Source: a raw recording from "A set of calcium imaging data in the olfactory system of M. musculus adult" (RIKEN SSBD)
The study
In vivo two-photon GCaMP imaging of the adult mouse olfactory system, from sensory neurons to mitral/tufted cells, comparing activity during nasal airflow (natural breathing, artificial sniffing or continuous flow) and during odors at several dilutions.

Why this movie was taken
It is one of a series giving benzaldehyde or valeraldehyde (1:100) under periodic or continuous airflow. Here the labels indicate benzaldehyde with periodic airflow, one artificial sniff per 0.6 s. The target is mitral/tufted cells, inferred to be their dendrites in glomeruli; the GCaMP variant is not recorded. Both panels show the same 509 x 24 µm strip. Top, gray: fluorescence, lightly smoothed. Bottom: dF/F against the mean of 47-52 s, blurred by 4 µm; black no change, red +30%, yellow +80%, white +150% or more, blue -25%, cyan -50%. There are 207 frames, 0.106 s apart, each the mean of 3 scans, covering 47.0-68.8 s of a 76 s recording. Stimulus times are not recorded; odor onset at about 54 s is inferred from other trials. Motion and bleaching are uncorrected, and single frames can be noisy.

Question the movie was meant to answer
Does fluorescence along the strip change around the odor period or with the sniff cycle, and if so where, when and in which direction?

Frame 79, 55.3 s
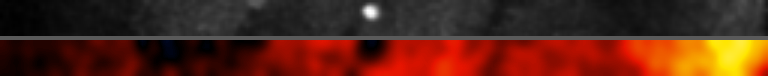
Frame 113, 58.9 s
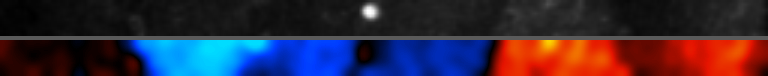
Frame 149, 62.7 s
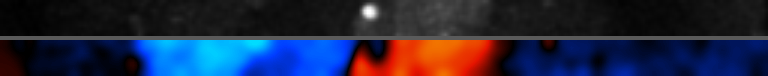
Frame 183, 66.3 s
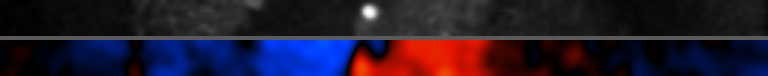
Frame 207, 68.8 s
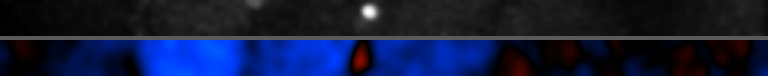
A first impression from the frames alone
The strongest airflow follower fires one odor burst, then loses its sniff bursts until well after odor drive ends elsewhere. Seen: before odor this glomerulus swings from about -27% to +22% on each sniff. It bursts once at about 54.7-54.9 s, is below its mean by 55.5 s and stays near -40 to -45% at all sniff phases through 60.7 s, below its own pre-odor trough. Peaks return stepwise from 63.1 s (-31%, then -20%, then above the mean at 65.5 s), while the odor-driven far end has been quiet since about 61 s. Inference: something abolishes airflow drive and also removes tonic calcium that was present between sniffs. Candidates are depolarization block or adaptation of the sensory neurons, benzaldehyde acting as antagonist or inverse agonist at this receptor, or slow GABA-B inhibition of the terminals. Odor cancelling an airflow signal in the same sensory channel would be notable.

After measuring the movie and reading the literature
An odor briefly excites, then silences, an airflow-driven glomerulus
In one spot of a mouse olfactory bulb that follows each puff of air, benzaldehyde set off one large burst and then silenced the air-driven rhythm for several seconds in both of two trials, and the rhythm came back at a different moment of the sniff.

What cannot be tested comes first: there is no blank, dose series, sensory-terminal imaging, drug or flow trace for this field, and all counts come from one glomerulus in one field. The cause is therefore a guess.

What is seen is clear. This glomerulus follows the artificial sniffs more strongly than its neighbors, with amplitude 43 against 4-17. At benzaldehyde onset it bursts to 221, above its usual peaks of 156, then falls within a second below its mean. From 57 to 60.7 s it sits at 43±3, below every earlier trough, with 6% of its rhythm left. This happened in 2 of 2 benzaldehyde trials with periodic airflow. In 2 of 2 valeraldehyde trials the rhythm was roughly halved but kept. With continuous flow, benzaldehyde also gave a burst and then a fall to half of baseline, still present at the end.

Two parts of the first account need correction. Drive had not ended elsewhere: one neighbor made its largest bursts after 61 s. And the returning peaks are not the old ones. They come 115-119° away from the original phase, against 0-1° with valeraldehyde. Five of six regions shift, by unequal amounts, so a uniform timing slip is unlikely.

Frame averaging and the cut of the recording cannot create the drop or the odor-specific shift, since valeraldehyde movies are processed identically. Lateral drift is under a micron, but depth was not measured and texture matches less well in this glomerulus than in neighbors.

I favor over-excitation of the sensory neurons followed by adaptation or depolarization block, at about even odds. Airflow sensing is thought to share their pathway, so both drives would go. Its best support is movie 80: at 61.5-63 s no strip column is more than 20% above baseline, yet suppression persists. Against it, recovery runs opposite to decline of the overactive neighbor (r = -0.77, -0.73), as release from inhibition would; a small rhythm survives odor pulses under continuous flow; and simple recovery predicts no phase shift. Lingering odor is a weak account of that shift, because post-odor phases differ from in-odor phases by more than 100° in five of six regions. A pure antagonist does not fit the first burst.

The nearest paper opened, PMC8059884, reports strong adaptation at high concentration and suppression matched by lost glutamate input. What is left is loss of the airflow rhythm in a single glomerulus and its return at a new phase. The probable source, Iwata et al. 2017, could not be read and may plot these trials. I score this as a clear new case of a known kind.

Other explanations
1. Lateral or feed-forward inhibition of M/T cells, or slow GABA-B inhibition of terminals (about 0.3). For: late neighbor is hyperactive during the recovery in 2 of 2 periodic trials and anticorrelates with it; neighbors are active during odor. Against: in movie 80 no strong activity in the strip after 61 s, yet -50% persists; valeraldehyde drives late and far2 harder without abolishing the rhythm, 2 of 2. Unseen glomeruli are not excluded.
2. Benzaldehyde as antagonist or inverse agonist at this receptor (about 0.15). For: tonic and rhythmic signal both lost. Against: the first burst (221 vs sniff peaks 156; 249 vs 171) shows agonism first. A dose series was not available.
3. Focus change, motion or bleaching (under 0.05). Against: sub-micron lateral drift, recovery, odor specificity. For: lower texture correlation in this glomerulus, and depth was not measured.
4. Apparatus sniff timing changed only in benzaldehyde trials (under 0.05). Against: unequal ROI shifts, near only -17°, none in valeraldehyde. No flow trace exists to settle it.

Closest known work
Nearest opened: PMC8059884: glutamate input to M/T dendrites becomes strongly adapting at high odor concentration, and M/T calcium suppression nearly always goes with reduced glutamate input, with sensory adaptation or receptor inhibition offered as causes. Same: excitation then adaptation, suppression below baseline. Left as new relative to the passages read: one glomerulus losing its airflow rhythm after one burst, and its return at another phase.
PMC7198493 (opened): mechanical puffs silence OMP-knockout sensory neurons by depolarization; ex vivo mutant.
PMC4585128 (opened): 30 s odor habituates M/T glomeruli through reduced peripheral input; tests odor pulses, not airflow drive.
PMC11908152 (opened): high-affinity M/T glomeruli respond less at high concentration, attributed to inhibition.
PMC7378796 (opened): odor-evoked phase advance in mitral cells, during odor.
PMC7335155 (opened): antagonism in sensory neurons, for mixtures.
PMC6597857 (opened): brief post-odor transients attributed to incomplete clearance.
PMC3027679 (opened): airflow drives bulb rhythm; flow rate reshapes odor responses in rat.
Lecoq 2009, PMC6666444 (tried, not open) and Inagaki 2020 (not opened): known from citations only.

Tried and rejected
Rejected: lateral motion, clipping, duplicated movie, bleaching (recovery and odor specificity), uniform clock shift. Focus change is unlikely but depth was not measured. 
Processing: each frame averages 3 scans at 0.106 s, about 5.6 frames per sniff, so averaging smooths peaks but cannot make a slow drop below the troughs or an odor-specific phase shift; valeraldehyde movies processed the same way show 0-1° shift. dF/F without offset subtraction changes percentages, so raw levels are used; the detector offset is unknown, so percentages here are relative. The excerpt ends at 68.8 s of 76 s, so return to the original phase later cannot be judged.
Not available: blanks, doses, terminal imaging, drugs, flow traces, another animal. Residual odor as the simple cause of the shifted return came out against. Ten searches did not find the source paper or this exact result.

